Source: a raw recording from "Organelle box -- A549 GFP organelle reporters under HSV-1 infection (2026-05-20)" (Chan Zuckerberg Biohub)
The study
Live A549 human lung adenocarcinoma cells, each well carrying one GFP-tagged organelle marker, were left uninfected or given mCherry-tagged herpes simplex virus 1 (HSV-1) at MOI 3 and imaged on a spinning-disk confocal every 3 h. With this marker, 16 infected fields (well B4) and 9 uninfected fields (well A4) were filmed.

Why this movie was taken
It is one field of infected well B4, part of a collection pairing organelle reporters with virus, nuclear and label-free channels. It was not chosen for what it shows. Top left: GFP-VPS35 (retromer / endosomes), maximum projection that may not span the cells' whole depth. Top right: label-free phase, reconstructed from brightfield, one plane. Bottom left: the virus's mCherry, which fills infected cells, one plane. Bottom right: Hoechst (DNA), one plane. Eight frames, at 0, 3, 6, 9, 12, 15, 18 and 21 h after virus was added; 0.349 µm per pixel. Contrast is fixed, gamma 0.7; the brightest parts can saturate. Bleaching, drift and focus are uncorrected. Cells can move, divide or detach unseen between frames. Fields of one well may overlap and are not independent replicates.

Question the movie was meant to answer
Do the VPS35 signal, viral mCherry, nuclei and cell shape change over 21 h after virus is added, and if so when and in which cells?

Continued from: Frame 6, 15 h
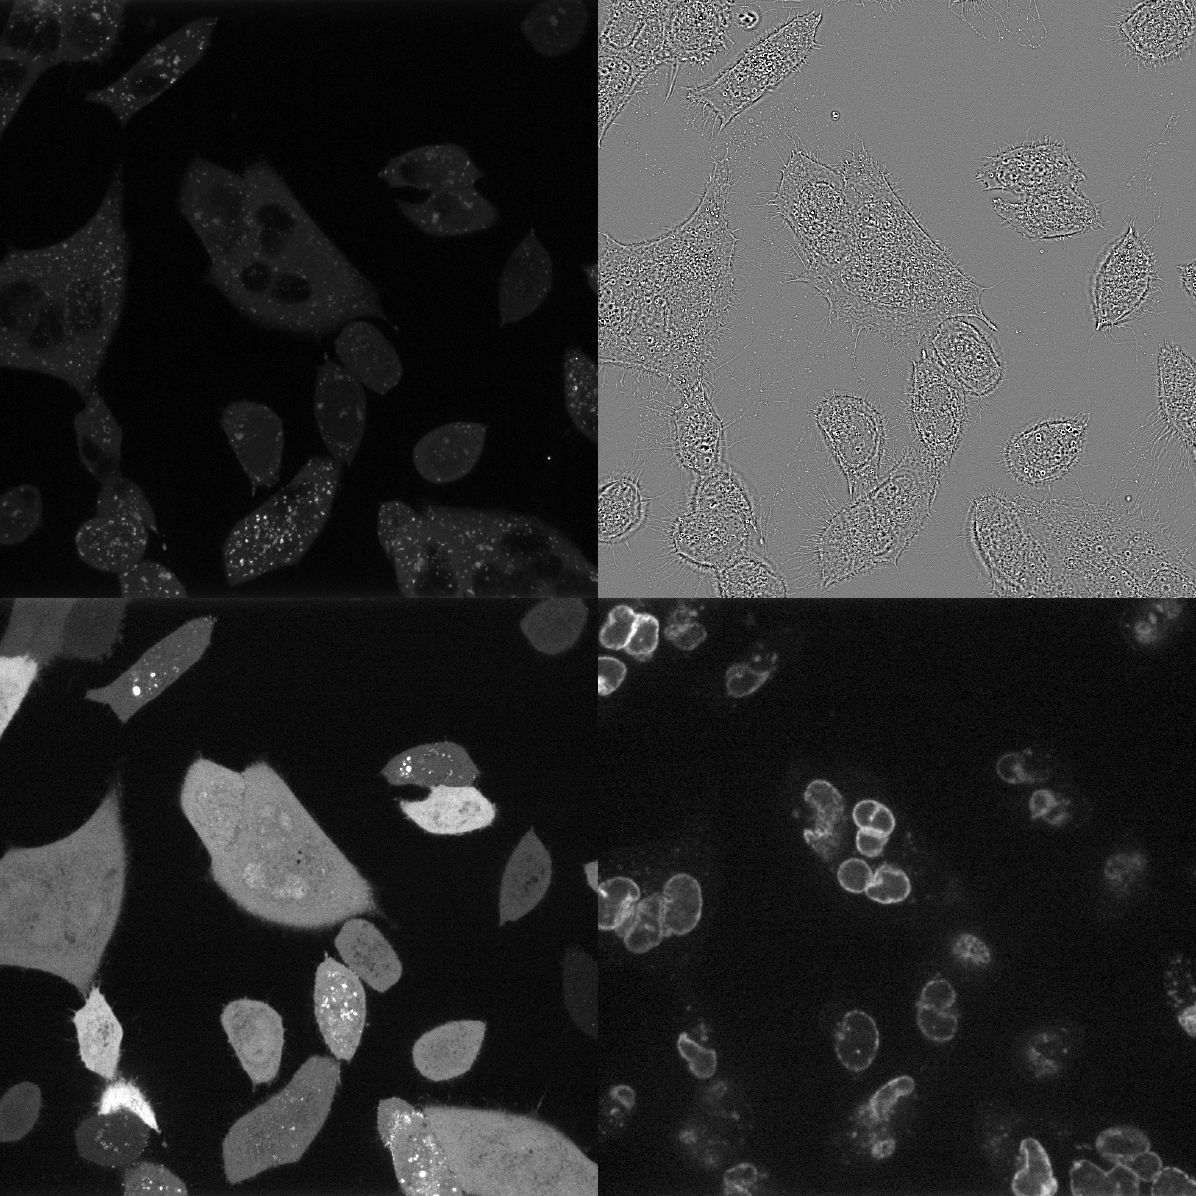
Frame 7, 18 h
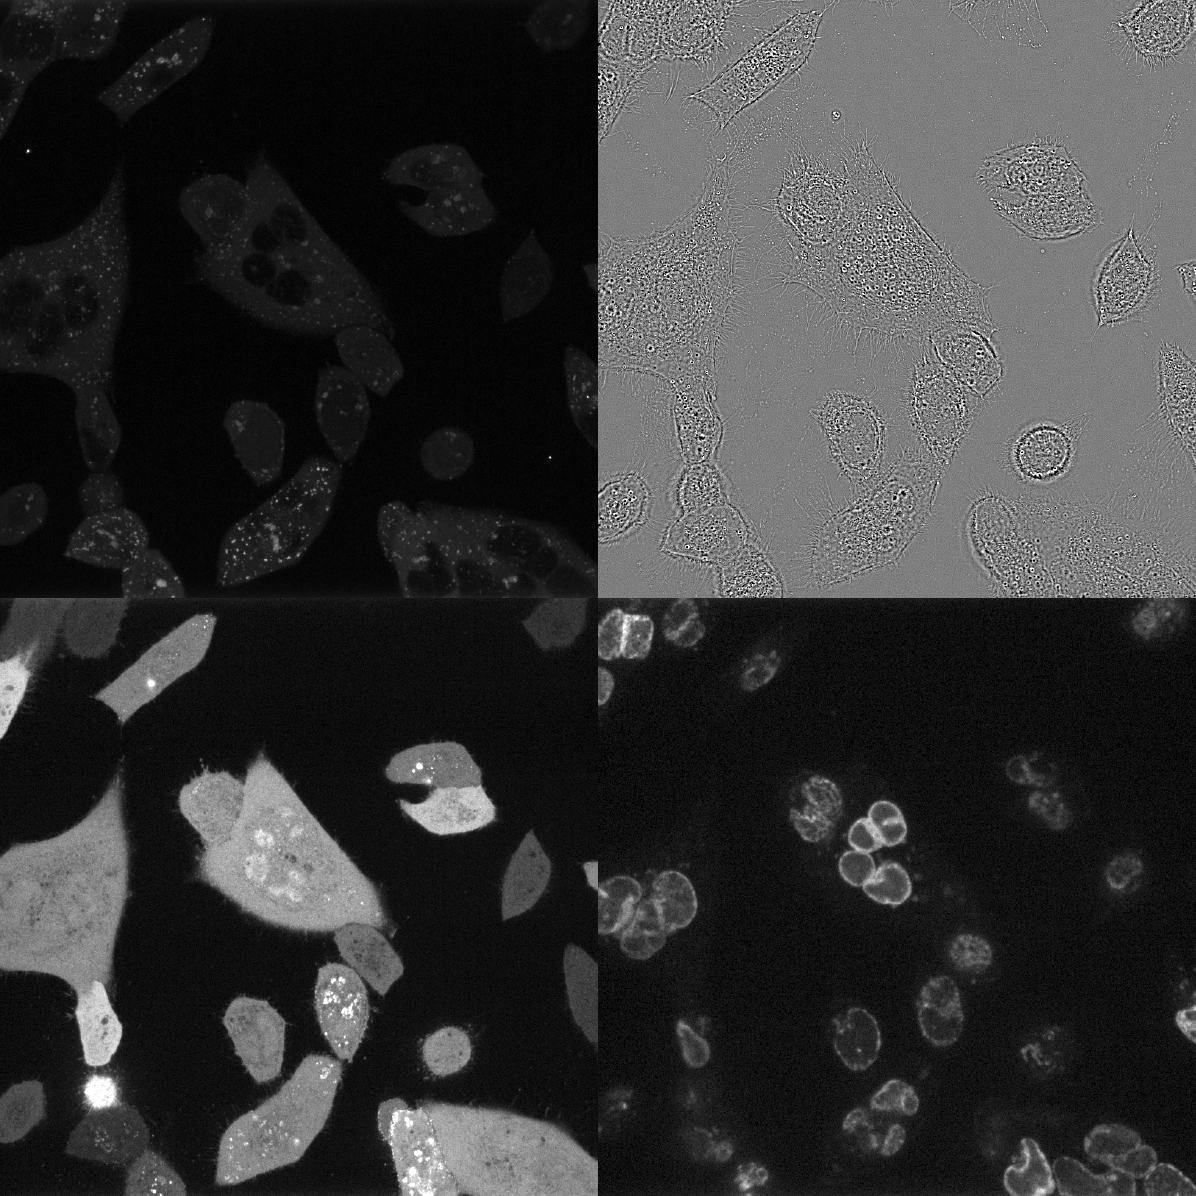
Infection is now pushing individual cells down different late paths. The isolated cell to the right of the lower island has rounded into a ball, leaving retraction fibres, and the intensely mCherry-positive cell in the left-hand chain has shrunk from a crescent to a compact sphere. Such rounding may be cytopathic, but neither cell has visibly lysed, and earlier contraction here was not always lasting.

The multinucleate cell now concentrates mCherry in bright patches over most of its hollow nuclei, probably nuclear viral compartments that have matured or accumulated reporter. Its mCherry has kept rising while its upper neighbour's has levelled off, so the border between them is sharp again and the two remain separate cells. The left-hand spindle and its neighbour remain one even cytoplasm around clustered nuclei, which favours fusion there.

The elongated upper cell has gained diffuse mCherry while losing most clumps, so clumping is not simply progressive. The cell wedged beside the large fused cell at the lower right is instead packed with them. The lower island has gained clumps yet keeps bright VPS35 puncta, some gathered into coarse central masses, so part of its retromer remains endosome-associated.

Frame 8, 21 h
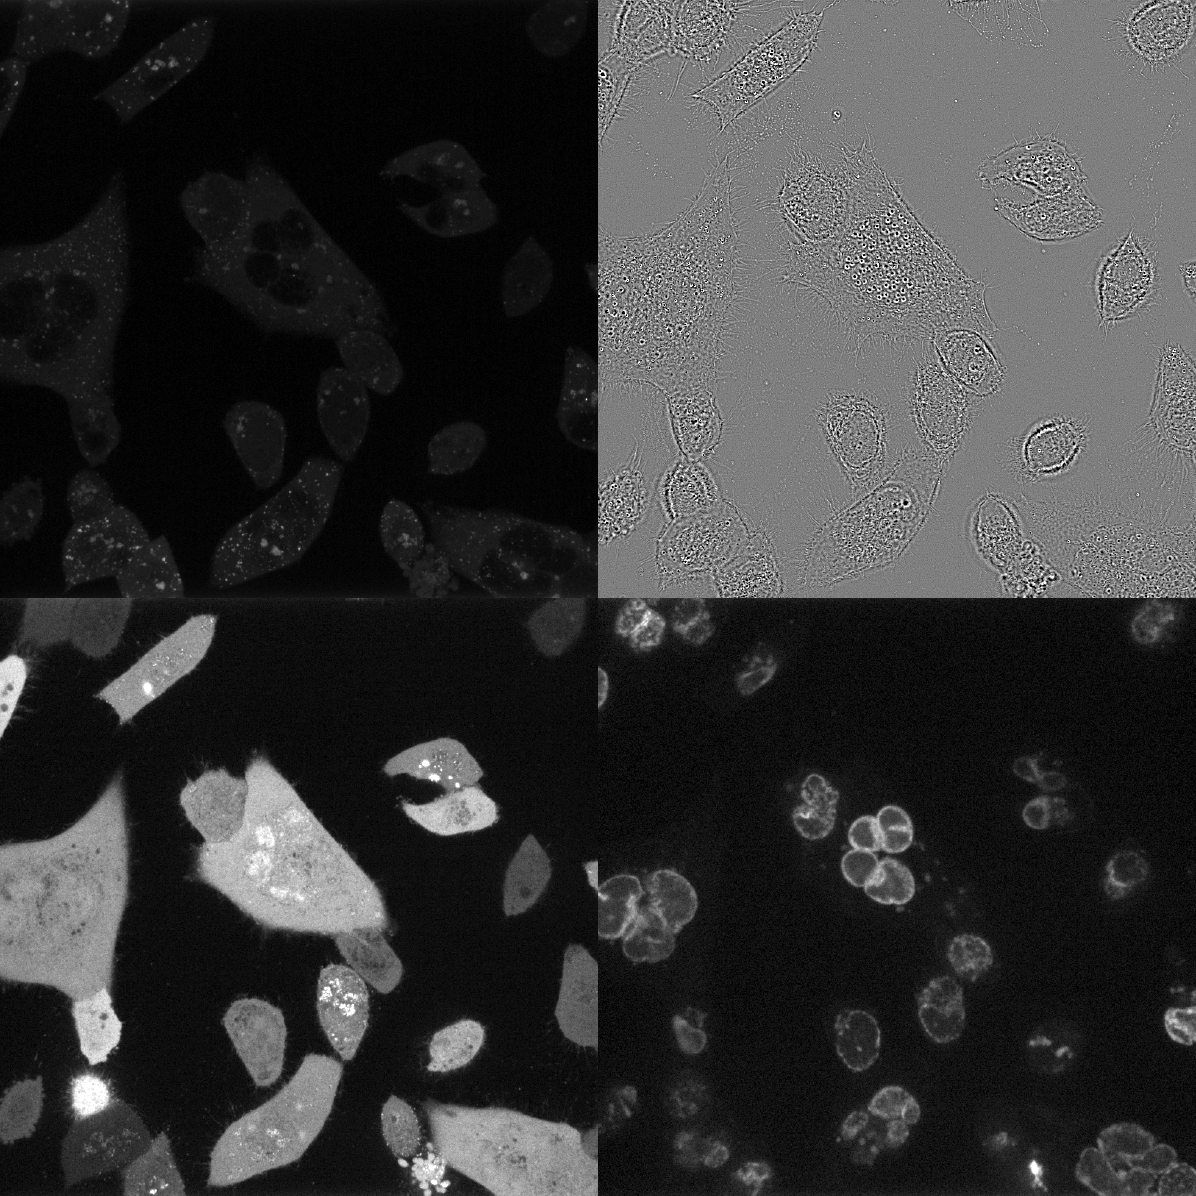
An infected cell has now probably died. Beside the large fused cell at the lower right, the cell packed with mCherry clumps at 18 h has broken into a cluster of blebs, and its Hoechst signal has collapsed into a small, intense mass. Condensed DNA with blebbing suggests apoptosis-like death, though secondary necrosis is possible. Its clumps need not be the cause: the cell in the chain above the lower island stays intact with similar ones.

The ball-shaped cell near that island has re-spread into an oval, so its rounding was not terminal; its Hoechst is now a few compact clumps.

The central multinucleate cell has brightened again while its upper neighbour stayed dimmer behind a sharp border, so these two cytoplasms are not mixing. The left-hand spindle and its neighbour remain evenly filled.

VPS35 puncta persist in the lower island but look dimmer and sparser, while its mCherry clumps fade. Across the field, total VPS35 signal is now about a fifth of its starting value, and haze has faded along with puncta. Uninfected fields, filmed the same way, keep their puncta and most or all of their total signal, so bleaching alone cannot explain this. Recent loss therefore looks more like falling reporter, as HSV-1 shutoff of host expression could cause, than like retromer moving from endosomes to cytosol.

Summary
Retromer, marked by VPS35, cycles between cytosol and endosomes, where it retrieves membrane proteins. At 0 h A549 cells formed spread sheets with many VPS35 puncta, oval nuclei and no mCherry. By 3 h they were contracting and losing contacts, while only one cell had faint mCherry; by 9 h cell cover had nearly halved, then it held steady. Reporter reached about eight cells by 6 h, most by 9 h and nearly all by 12 h, showing asynchronous viral expression. From 9 h, and clearly by 12 h, many nuclei became Hoechst shells around dim interiors; several later swelled. This fits viral replication compartments displacing chromatin, as known for HSV-1 (PMC6832731). From 9–12 h some neighbours with unequal mCherry became single evenly filled cells, probably by fusion. mCherry clumps appeared in some cells from 9 h and later grew or faded. Nuclear mCherry patches emerged in the multinucleate cell by 15 h. One cell had blebbed and condensed its DNA by 21 h, probably dying; most others remained attached. VPS35 signal fell to about a fifth, but puncta persisted.

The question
Largely answered for this well. mCherry rises cell by cell: one cell at 3 h, about eight at 6 h, nearly all at 12 h. Cell shape changes first, at 3 h, often before detectable mCherry; nuclear hollowing is clear by 12 h, mainly in positive cells, and one death appears at 21 h. VPS35 changes in two ways. Puncta thin relative to cytosolic haze mainly by 6–9 h, as cells contract, which may partly reflect thicker cells in projection. Puncta and haze then both fade to 21 h, unevenly: the lower island kept bright puncta to 18 h despite mCherry. Two other fields of the infected well show the same trends. Three uninfected fields gain cover, keep their puncta and retain 90% or more of their total VPS35 signal, so bleaching alone cannot explain either change. Contraction and VPS35 loss therefore go with the infected well, but one well per condition and no identified mock inoculum leave virus and inoculum effects unseparated.

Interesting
1. Contraction precedes clear reporter and partly reverses in some cells (3–15 h). Uninfected fields do not contract. Early viral signalling or inoculum stress could cause it. The sequence is clear, the cause uncertain. Compare mock and UV-inactivated inocula with minute-scale imaging.

2. Three groups of neighbours become single evenly filled cells: at the lower right and beside the left-hand spindle (9–12 h), then the spindle itself and the lower island (12–15 h). Glycoprotein-driven fusion is likely, and could carry reporter into cells not yet expressing it, though overlap is possible; the central pair looked matched at 15 h only because one brightened to the other's level. Test with mixed cytoplasmic dyes, membrane labels and a fusion-defective gB virus.

3. VPS35-GFP falls in total, not just at puncta, while some late spots look coarser, notably in the elongated upper cell and lower island. Host shutoff could lower reporter and endosomes may be enlarging or clustering. Overexpressed VPS35 reduced HSV-1 output elsewhere (PMC8066283), so the reporter itself might alter infection. mCherry clumps are cell-specific and can fade; they could be endolysosomal reporter or viral assemblies. VPS35 is a projection and mCherry one plane, so apparent overlap cannot show colocalization. Test with VPS35 blots, matched z-stacks, LAMP1 and capsid staining.

